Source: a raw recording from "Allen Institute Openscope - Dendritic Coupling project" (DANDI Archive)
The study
Awake, head-fixed mice, free to run on a wheel, watch Gabor-patch sequences and natural movies to which they were habituated; later sessions violate the learned patterns. Two depths of visual cortex are imaged together to ask whether coupling between apical dendrites and somata depends on how well visual input matches predictions.

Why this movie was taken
It is one of many sessions, not chosen for what it shows. Female, 114 days old, Rbp4-Cre;Camk2a-tTA;Ai93, area PM; GCaMP6f in layer 5 pyramidal neurons (brighter when calcium rises). Two-photon, 9.5 Hz. Left: nominal 12 µm, aimed at apical dendrites. Right: nominal 323 µm, aimed at cell bodies. Bright cells can ghost at the same spot in the other panel. Clip 0 to 50.12 s, 160 frames, each averaging 3 raw frames (about 0.31 s), so faster changes are blurred. Motion-corrected and denoised by the authors; fixed contrast set separately per panel, gamma 0.7; scale not recorded. Movies: 'flower' forward 0.8–9.8 s; 'Touch of Evil' forward then reversed 10.8–19.8 s; reversed then forward 20.8–29.8 s; 'flower' forward then reversed 30.8–39.8 s; reversed 40.8–49.8 s; blank screen between. Running about 0 cm/s, except a mean of 1 around 30–32.5 s.

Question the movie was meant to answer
Does calcium change in either plane during forward and reversed movies, where and when, and do the two planes change together?

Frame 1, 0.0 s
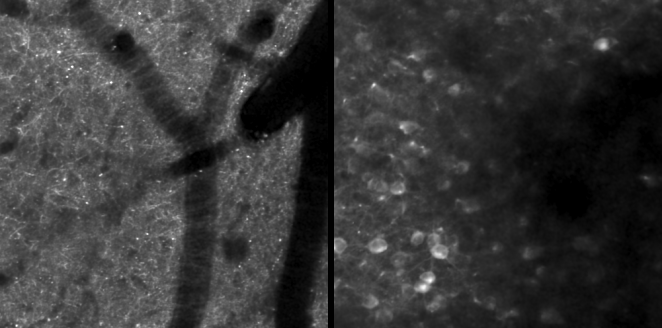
Layer 5 pyramidal neurons in visual area PM span both planes: their cell bodies lie deep, while their apical dendrites climb to the surface and branch into tufts in layer 1. Feedforward and local input reaches mainly the basal and perisomatic dendrites, whereas the tufts receive much long-range feedback, which may carry predictions. In other work, sodium spikes at the soma and calcium spikes in the apical dendrite can drive each other, and both let in the calcium that GCaMP6f reports. Familiar movies played forward and reversed will now test whether the two compartments respond together.

Here the mouse is still and facing a blank screen. In the superficial plane, fine processes and bright puncta form a dense tuft meshwork, interrupted by unlabelled pial vessels. In the deep plane, many somata appear as rings because GCaMP stays largely out of the nucleus, as expected in healthy cells. The large vessels probably shade the dim side of this plane, so few visible cells there need not mean few or silent neurons. The brightest somata could be active or simply express more indicator; one frame gives a starting level, not a response. Nor can tufts be matched to their own somata by position alone.

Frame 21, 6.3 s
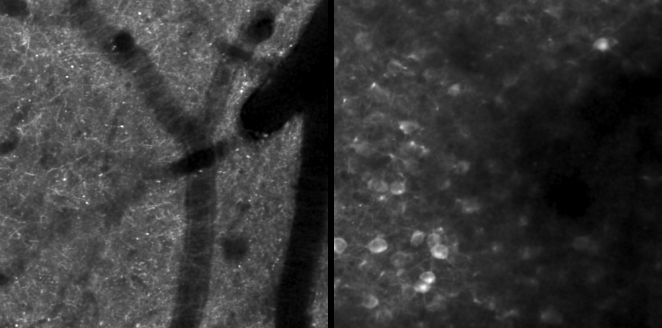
During the forward flower movie, a few layer 5 neurons fire sparsely and at different times, while most keep a steady calcium level. One soma that was bright on the blank screen has already dimmed by 0.9 s; its calcium probably rose before the movie, so the fade is not evidence of a visual response. From 2.5 to 3.2 s several somata in the main group brighten in turn. At 3.5 s a compact structure higher up, perhaps the base of an apical trunk, brightens with a thin process running down from it, and one of a touching pair follows at 3.8 s. They fade within about 1.5 s, as expected for GCaMP6f after a brief spike burst.

In the tuft plane, mostly scattered puncta flicker, probably spines, thin dendrites or layer 5 axon boutons. One forked branch, however, lights up at 3.5 and 3.8 s, in the same two frames as the compact structure. It lies at a different spot, so it is not a ghost. This is a first small hint that the planes can rise together, but one coincidence cannot show that branch and cell belong together. Such staggered firing could reflect preferences for different movie moments or spontaneous activity; one presentation cannot decide.

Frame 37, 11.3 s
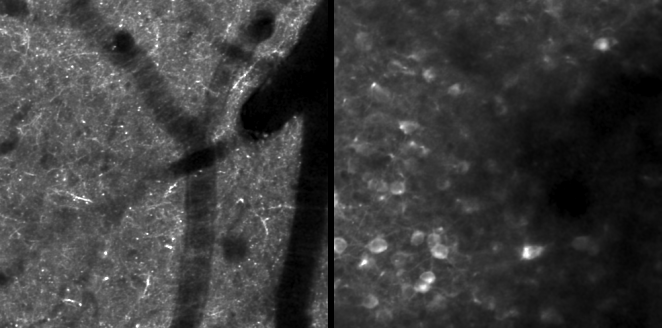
Layer 5 neurons stay quiet until late in the flower movie, then small events pass through both planes. At 8.8 s a soma in the shaded zone brightens, confirming that neurons there are active though dim. A long, thin, beaded process, probably a dendrite, lights up among the somata, and short tuft branches glow near the large vessel. At 9.1 to 9.5 s a different, long and straight tuft process lights up with a process at the edge of the deep plane. At 9.8 to 10.1 s the forked tuft branch and the compact deep structure from 3.5 s brighten together again. This repeat makes it more likely that they are one neuron.

At 11.3 s, about half a second into "Touch of Evil", calcium rises broadly in both planes for the first time. Many separate tuft segments glow while a second shaded soma and a couple of small cells in the main group brighten. The segments may be pieces of one or a few tufts crossing the plane, invaded by back-propagating spikes or an apical calcium spike. They do not overlie the bright soma, so they are not its ghost. Timing fits a movie-onset response, but it is one trial; shared timing does not show these tufts belong to these somata.

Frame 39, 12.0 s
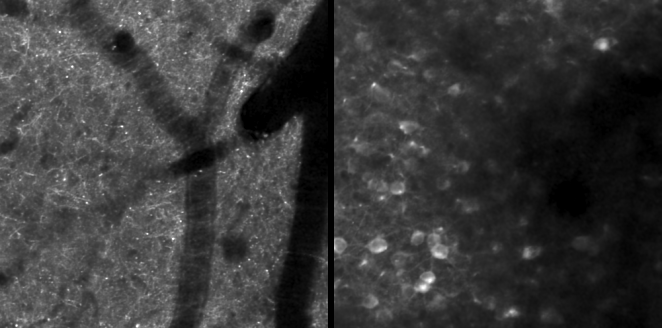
The shared calcium rise ends sooner in the tufts than in the soma. Most tuft segments have dimmed by 11.7 s and nearly all are back in the meshwork by 12.0 s, while the bright shaded soma fades more slowly and is still above its neighbours. The two small cells in the main group have also dimmed, so this was a brief episode, not activity sustained through "Touch of Evil". Thin dendrites have a high surface-to-volume ratio and usually clear calcium faster than somata, which could explain the lag. Longer somatic spiking, or tufts belonging to other cells, would look the same.

At 12.0 s another soma brightens near the far edge of the deep plane, with a diffuse patch at the opposite edge, probably a cell slightly out of focus. No tuft rise accompanies them. Their branches may lie outside this plane, or their spikes may not have invaded the tuft strongly, so this does not establish uncoupling.

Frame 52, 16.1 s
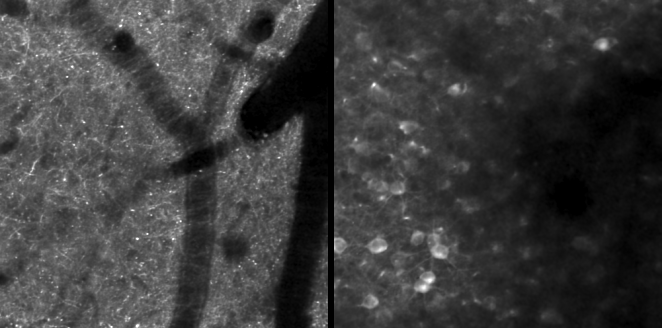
Layer 5 neurons keep firing sparsely and in turn through "Touch of Evil", and the two compartments do not consistently rise together. The shaded soma and diffuse patch from 12.0 s have dimmed by 12.6 s. At 13.2 s two short tuft segments flash while compact spots brighten among the deep somata, all largely faded by 13.9 s. They do not overlie one another, so they are not ghosts. An elongated deep spot rises and falls with the tuft segments and may be the apical trunk of a still deeper cell. Another spot is the compact structure of 3.5 and 10.1 s; this time its forked partner branch stays quiet, as if a weaker burst had failed to reach the tuft.

By 14.8 s a soma in the upper part of the main group is bright, then declines over about a second, as after a short burst; no obvious tuft rise accompanies it. A soma low in the group brightens at 15.4 to 15.8 s. If the movie reverses halfway, near 15.3 s, the first soma rose too early to be signalling the reversal. From 15.8 s one tuft segment lights up, and a small deep process joins at 16.1 s, too little to call a mismatch response.

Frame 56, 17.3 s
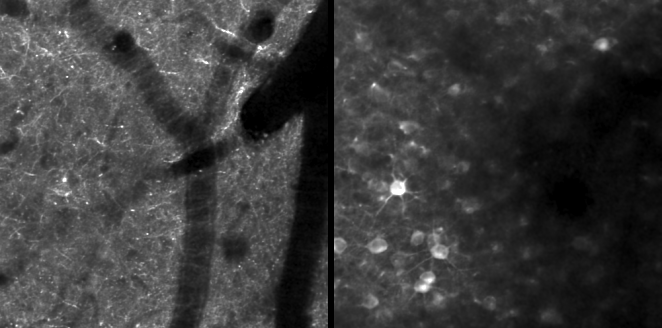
One layer 5 neuron fires strongly while many tuft branches light up, the second broad joint calcium rise. A soma in the main group is an ordinary ring through 17.0 s, then at 17.3 s it is the brightest cell and its radiating basal dendrites fill with signal. So fast and large a rise suggests a burst, with spikes back-propagating into those dendrites. Most neighbours do not change, so this is not population-wide.

Separate tuft segments, mainly around the branching vessels, peak in the same frame. They had already reached about a third of that level at 17.0 s, while this soma was still at baseline. An apical calcium spike preceding the somatic burst would fit, but so would branches of another cell whose soma is out of view, or shared input to different cells. Most segments lie far from the soma's matching position, so they are not its ghost, but a compact tuft glow almost directly over it could be. The rise comes about 2 s after the probable reversal, so it is not a prompt mismatch response. The tuft branch and small deep process from 16.1 s faded before it.

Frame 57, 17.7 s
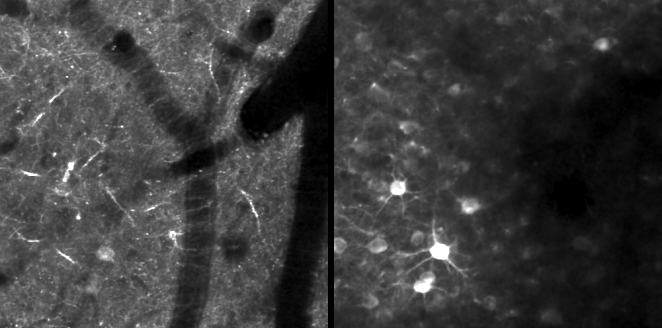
Layer 5 activity passes from one neuron to several, and tuft calcium moves to new branches with it. A soma low in the main group, still a ring at 17.3 s, now glows solidly, with calcium filling its basal dendrites and one thicker process that may be a tilted apical trunk. The lower cell of a touching pair and a soma at the group's edge also brighten. The first burster stays bright, while many other neighbours barely change, so a subset of cells is active.

In the tuft plane, most segments beside the branching vessels have dimmed, and a different, wider set lights up, probably parts of other tufts. This second wave with new somatic bursts strengthens the case that the planes can rise together, though apical spikes, back-propagation and shared input all still fit. Two soma-shaped glows in the tuft plane match the brightest deep cells and are probably ghosts; the thin branches do not.

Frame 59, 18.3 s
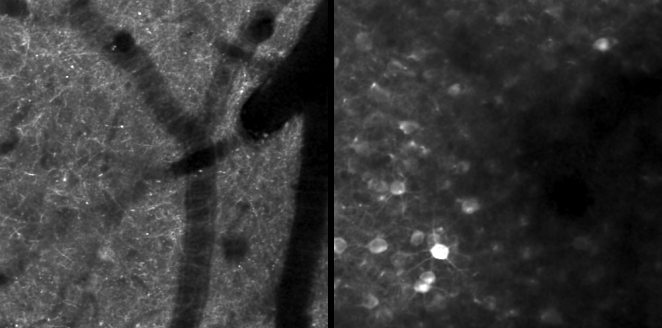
The joint burst is ending, and calcium falls in tufts and basal dendrites while one soma stays very bright. Tuft segments dim by 18.0 s and almost all rejoin the meshwork by 18.3 s, with no new branches replacing them. In the deep plane, the first burster drops most of the way by 18.0 s and is nearly a ring again. The lower cell of the touching pair fades more gradually, and the soma at the group's edge also dims.

The strongest cell is the most informative, because its basal dendrites and possible trunk fade while its soma still glows solidly. This lag within one neuron supports faster calcium clearance from thin processes, so somata outlasting tufts need not mean uncoupling. The soma's display is saturated, however, and its probable ghost in the tuft plane weakens by 18.3 s, suggesting that somatic calcium is falling too. The movie is still playing, so its offset cannot explain this decline.

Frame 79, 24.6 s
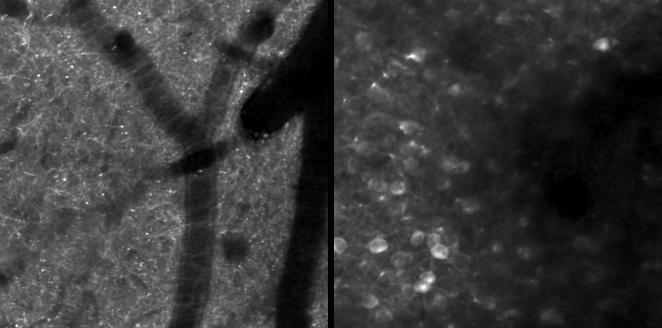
Layer 5 activity returns to short bursts of single cells, some with small sets of tuft branches. The strongest burster is dimmer by 19.2 s and close to a ring by 20.5 s, so its somatic calcium outlasts the tuft signal by at least a second. At 19.2 s the compact deep structure and its descending process brighten, and the forked tuft branch glows with them for the third time, as if they are parts of one neuron. At 19.5 s a soma low in the group saturates within one frame, with calcium in its processes, as several short tuft segments near the same edge flash. A soft tuft-plane glow matching that soma is probably its ghost; the thin segments are not.

At 20.2 to 20.5 s, on the blank screen, a small soma beside the old burster glows intensely, then is nearly a ring by 21.4 s. It could be an offset response or spontaneous firing. At 20.8 s, as the new movie begins in reverse, several separate tuft branches light up without a new deep burst and fade by 21.4 s. Onset drive to cells whose somata are out of view would fit, but so would chance. A few somata then brighten modestly at 23.3 and 24.0 s. At 24.6 s one upper soma fires with a short branch at the tuft plane's corner, before any midpoint switch.

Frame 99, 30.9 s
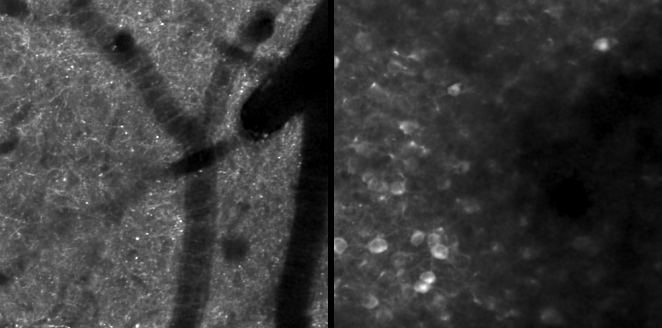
One neuron bursts soon after the probable midpoint switch, and a larger tuft rise follows about two seconds later with different branches and deep cells. The upper soma of 24.6 s fades by 25.5 s. At 25.5 s the lower cell of the touching pair, active in the earlier joint burst, begins to rise; by 25.8 s it is saturated and its basal dendrites are filled. One long tuft branch and a few short segments flash with it and fade by 26.5 s, while the soma is still raised at 28.7 s. If the movie switches to forward near 25.3 s, a prompt response is possible, but one trial cannot show it.

At 27.4 s several branches near the pial vessels begin to glow as a blurred shaded cell starts to rise, and both peak at 27.7 s; one soma beside the main group brightens too. Their shared onset makes the shaded cell a candidate parent, but no more than that. By 28.4 s the branches have dimmed, and at 28.4 to 28.7 s the upper soma of 24.6 s fires again with the tufts quiet. At 30.9 s, the flower movie and slight running begin almost together, yet the tufts stay mostly quiet; one modestly bright soma was already rising on the blank screen.

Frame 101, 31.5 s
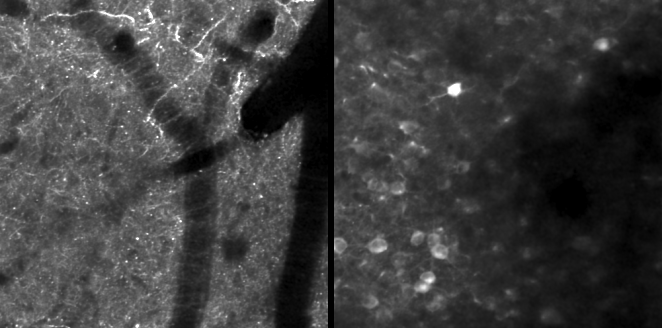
A large web of tuft branches lights up at the same pace as a small deep process, while one soma nearby starts a strong burst. At 31.2 s, several thin branches around the upper pial vessels reach about half their peak. A compact spot with a slanting, blurred tail, at the border of the shaded zone, has also reached nearly half of its own. By 31.5 s both are at their brightest, and one upper soma has gone from modest to display-saturating, with calcium filling a thin process beside it. Most somata do not change.

The spot is probably the tilted apical trunk of a deeper neuron, and its matching time course makes it a better candidate parent for these branches than the bursting soma. That soma fired at 14.8 s with no such branches. The branches therefore cannot be read as a tuft spike driving this soma's burst, though shared input could engage both. The branches trace neither the soma nor the spot, so they are not ghosts.

The rise follows flower onset by about 0.4 s, resembling 11.3 s, but slight running coincides and the first flower onset brought no such rise, so vision, movement and chance remain possible.

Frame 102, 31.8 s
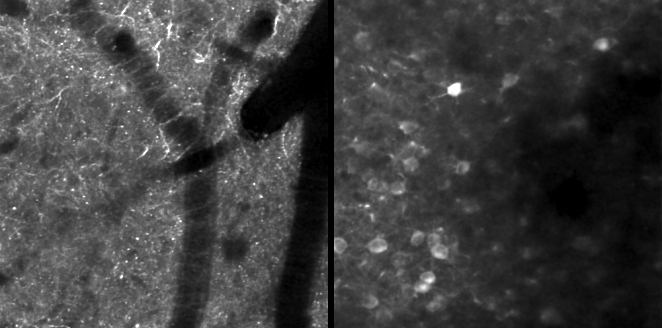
Calcium now shifts to a different set of tuft branches as more deep neurons join the episode, much as it did at 17.7 s. The long branch at the upper edge and the one crossing a pial vessel have largely dimmed within a frame, together with the slanting deep spot that rose with them. New segments glow near the upper vessels, around the vessel junction and farther out, so several tufts are probably active in turn rather than one tuft staying active.

In the deep plane, the upper soma remains display-saturated, and a second soma appears beside it at the border of the shaded zone. Its calcium and that of the new branches rise in the same frame, which makes it a candidate parent for some of them. The faint process where it lies barely brightened at 31.5 s, too little to say that its dendrite was active before its soma. Two or three other somata brighten modestly; most do not. The soft tuft-plane glow matching the saturated soma is probably its ghost, unlike the thin branches. Slight running still coincides.

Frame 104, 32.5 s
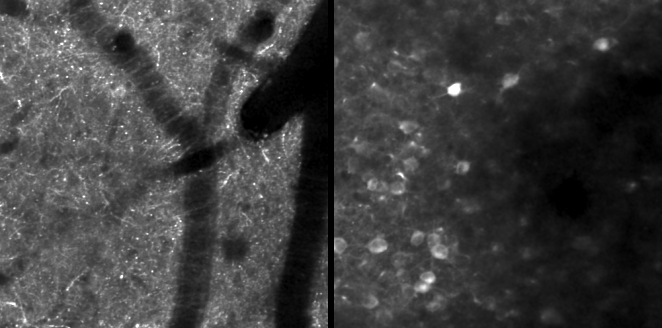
The first branches of this joint episode are fading, while calcium lingers in one soma and other branches and cells take brief turns. The second soma and its accompanying branches both peak at 32.2 s and ease by 32.5 s, and segments beside the large vessel and toward the lower edge light up as several upper branches fade. Beneath them the fine meshwork has risen throughout the tuft plane to its highest level yet, and that of the deep plane is still raised, while the unlabelled vessels stay dark. Many small dendrites and axons are therefore probably more active, as in a more aroused state; slight running coincides.

In the deep plane, the strongest soma stays display-saturated for about a second as its thin process dims, again consistent with faster clearance from thin dendrites, though more spikes could also sustain the soma. A ring-shaped cell at the group's edge rises and falls back within two frames, suggesting a brief burst. At 32.5 s, a short curved process lights up beside a soma that barely changes. It could be a local dendritic event or a dendrite or axon of an unseen cell. Since the fade begins while the movie is still playing and slight running is only ending, neither offset readily explains it.

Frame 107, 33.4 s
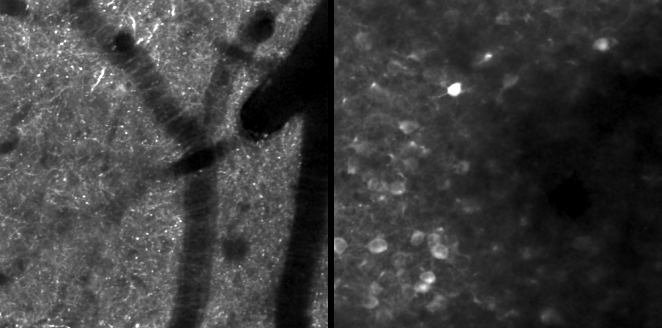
One layer 5 neuron stays strongly active while most branches of the episode fade, and a new tuft event then begins without it. By 32.8 to 33.1 s most tuft branches have dimmed, but the meshwork and its puncta remain brighter than before the movie in both planes, so background activity has not returned to its quiet level. The second soma, the ring-shaped edge cell and the curved process are fading; a small compact structure brightens at 32.8 s. The strongest soma has now stayed display-saturated for about 2 s, and its fine processes remain visible. That favours continued spiking over slow clearance alone, though saturation hides any partial decline.

At 33.4 s, several tuft branches flanking one pial vessel light up within a single frame, as a compact spot with a slanting, blurred tail brightens in the deep plane. The spot is probably a tilted apical trunk of a deeper cell, and the branches do not match its shape, so they are not its ghost. Trunk and tuft may belong to one neuron, but position cannot show it. Running has stopped and the probable reversal is still ahead, so neither readily explains this rise.

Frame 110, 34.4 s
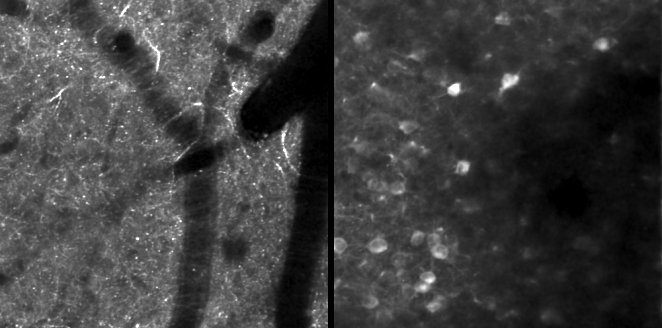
A tuft and soma combination from two seconds earlier returns: the branches that glowed at 32.2 s light up again as the second soma of that episode bursts again. The branches from 33.4 s persist through 33.7 s and mostly fade by 34.0 s, while the probable apical trunk dims more slowly, as expected for a thicker process if it belongs to the same cell.

At 34.0 s, the ring-shaped edge cell and another soma at the opposite side of the group brighten. By 34.4 s the branches by the upper vessel, around the vessel junction and beside the large vessel are bright in largely the same pattern as at 32.2 s, and the soma bordering the shaded zone fills with calcium into its processes. Both began to rise at 34.0 s. Because the same soma and many of the same branches rise together twice, they are probably parts of one neuron, though the ring-shaped cell was also active both times. The branches do not match the soma's shape, so they are not its ghost. Back-propagation or an apical spike would fit.

The long-active soma is finally declining, so its firing has probably slowed. The probable reversal, near 35.3 s, cannot have caused this rise.

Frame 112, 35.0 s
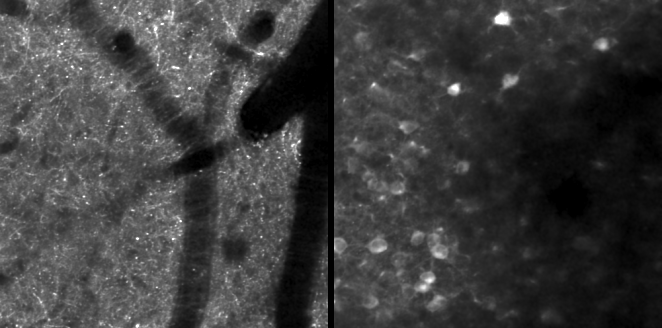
One more deep neuron bursts with its own set of tuft branches as the previous set fades. At 34.7 s, a soma at the upper edge of the deep plane jumps from dim to display-saturated within one frame. A branch beside the small upper vessel appears in that same frame, so the two may be linked, though one coincidence cannot show it. The branches of 34.4 s by the upper and large vessels are already dimming, and a new segment lights up between the two large vessels.

By 35.0 s the older branches have mostly faded, while those near the small upper vessel and beside the large vessel remain partly bright. The new burster remains saturated, with fine processes visible around it, so it probably fired a strong burst whose spikes spread into its dendrites. The soma bordering the shaded zone declines more gradually than the tufts, and the long-active soma is still bright. Slower somatic clearance or continued spiking could explain this lag. The meshwork is still raised in both planes. The probable reversal has still not occurred, so it explains neither the burst nor the tuft decline.

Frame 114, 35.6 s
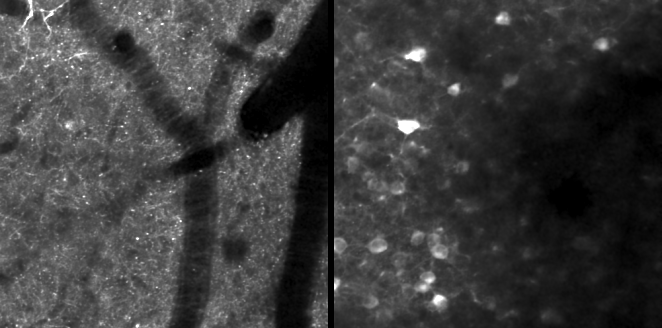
Two neighbouring layer 5 neurons burst almost together, and a thick, forked tuft branch rises with them. At 35.3 s both upper-group somata have reached about a third of their peak, a long dendrite running from the lower one has begun to glow, and the fork at the tuft plane's upper corner has reached a similar fraction. By 35.6 s both somata are display-saturated with calcium in several processes, and the fork is lit along its length. Neither plane visibly leads at this frame rate, so back-propagation and an apical calcium spike both fit.

A piece of this fork also glowed when the upper soma fired at 24.6 s, which favours that cell as its parent, although the cell fired at 28.7 s without it. The fork matches neither soma's position. A round tuft-plane glow matches the lower soma and is probably its ghost; thinner branches near the upper soma's position are ambiguous.

The onset coincides with the probable reversal, so a prompt response is possible. A burst also followed the probable switch near 25.3 s, but the forward-to-reversed switch near 15.3 s brought nothing comparable. A low soma peaks at 35.3 s and eases, while earlier bursters decline.

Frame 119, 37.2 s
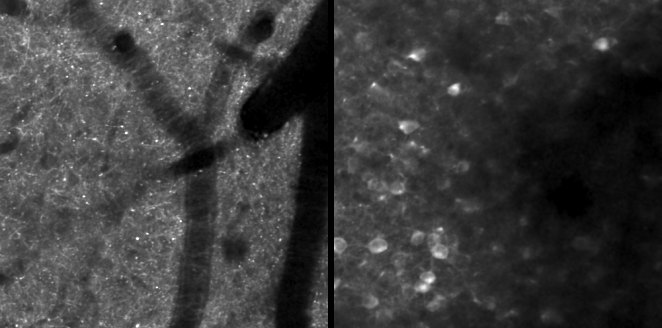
The paired burst at the probable reversal ends quickly, and calcium leaves the thin processes first. By 35.9 s the forked tuft branches have dimmed to half, and the long dendrite of the lower neuron has largely faded, while both somata remain bright. Tuft branches are quiet by 36.6 s, although the meshwork is still above its level before the movie. Both somata have fallen well below their peak by 36.3 s and then decline gradually. Their quick initial fall suggests brief bursts, and supports continued spiking as the reason another soma stayed saturated for about 2 s earlier. The round tuft-plane glow fades along with the lower soma, as a ghost should.

That long-active soma, which had been fading since about 34 s, brightens again at 36.3 to 36.6 s with no broad tuft rise, so it has probably fired a further burst that did not visibly reach this plane. A short tuft branch in another corner brightens at 35.9 s and fades, and a blurred spot beside the lower burster appears briefly at 36.3 s. Reversed playback continues, so any reversal response was transient; one trial cannot separate it from chance.

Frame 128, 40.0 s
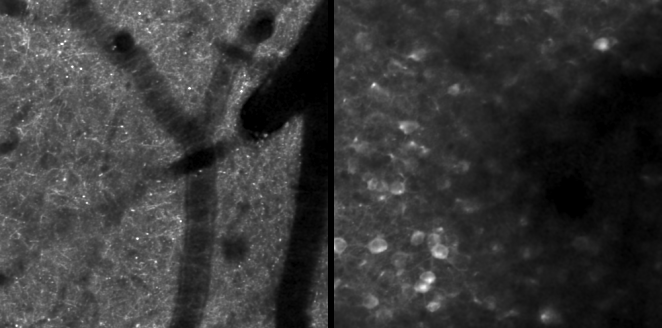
Layer 5 neurons return to sparse, one-at-a-time firing through the last part of the reversed flower movie, and the tuft branches stay quiet. The paired bursters keep declining toward baseline with no second rise, so ongoing reversed playback does not by itself sustain their firing. Around 37.5 s the fine meshwork of both planes brightens together once more, without running or bright branches, and by 40.0 s it is back near its level before the movie. Background activity in the network therefore seems to fluctuate separately from the large bursts.

At 37.8 s a small cluster of beads at the edge of the main group flashes, probably a fine dendrite or axon of one cell, as does a small spot beside the bright shaded soma. Both are fading at 38.1 s, when an upper-group soma rises; it stays bright at 38.5 s and is dim by 39.1 s. An edge cell brightens briefly at 38.5 s and a small cell at 39.1 s, each fitting a few spikes.

At 39.7 s a low soma and a blurred cell at the deep plane's lower edge brighten, and both persist at 40.0 s on the blank screen. Their rise is too close to movie end for an offset response to be likely. None of these events brings a broad tuft rise, so modest somatic firing often occurs without one visible in this plane; weak back-propagation or branches outside it could explain that.

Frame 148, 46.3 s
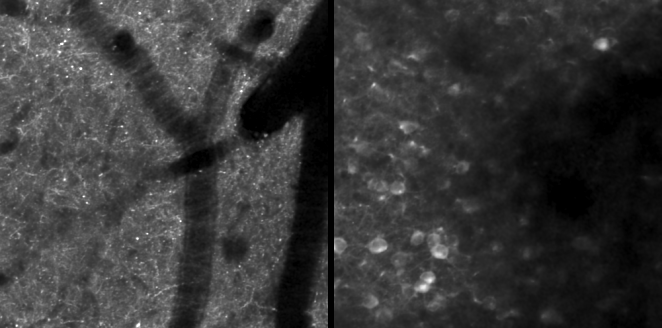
After seconds of single-cell firing, the tuft web of 31.2 s lights up again, together with the same deep process. The low soma and blurred edge cell fade by 41.0 s, a short tuft branch flickers on the blank screen, and movie onset brings no broad rise. At 41.9 s the upper cell of the 35.6 s pair saturates with calcium in its dendrites, while the forked tuft branch stays quiet. Either the fork belongs elsewhere or this burst did not reach it.

At 43.5 to 43.8 s the short tuft segments and elongated deep spot of 13.2 s flash together again. At 44.8 to 45.1 s many long branches around the upper vessels repeat the 31.5 s pattern as the slanting spot beside the shaded zone brightens with them. The soma that saturated then is silent, so it is not needed for this web. A loop beside the small upper vessel peaks slightly earlier with a curved process at the deep plane's upper edge. Repeats like these suggest that tufts and deep processes belong to single neurons; in V1, tuft events almost always appear at the soma too (PMC6974354).

The branches are nearly dark by 45.7 s, and at 46.3 s a thin branched process low in the tuft plane is up instead. The web fires in forward and reversed flower, but not at the same point of the first forward showing, so no single image explains it.

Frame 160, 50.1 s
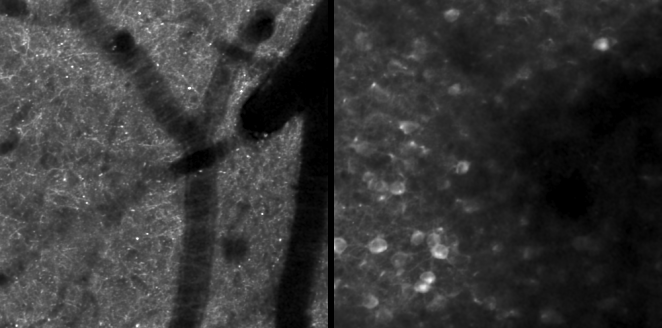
Late in the reversed flower movie, layer 5 firing again becomes a broad joint calcium rise after smaller events. The thin branched tuft process seen at 46.3 s peaks at 46.6 s, is fading at 47.0 s and gone by 47.6 s. One cell of an upper touching group rises modestly, then a blurred lower-edge cell. At 47.9 s the tuft loop beside the small upper vessel and the curved process at the deep plane's upper edge brighten together, as they did at 44.8 s, so they probably belong to one neuron. At 48.2 s a soma beside the touching group and its process begin to brighten, with a short tuft segment. By 48.9 s many thin branches glow around the upper vessels and their junction, as an upper-edge soma and the ring-shaped edge cell become bright. The branches are too thin and widespread to be somatic ghosts.

By 49.5 s the tufts are nearly quiet while the upper soma remains bright, and another soma briefly rises. By 50.1 s, just after movie end, activity is low.

This rise has no onset, probable switch or running to explain it. The planes therefore sometimes rise together, and the recurring pairs suggest coupling within single neurons, but this clip cannot tie that to playback direction.

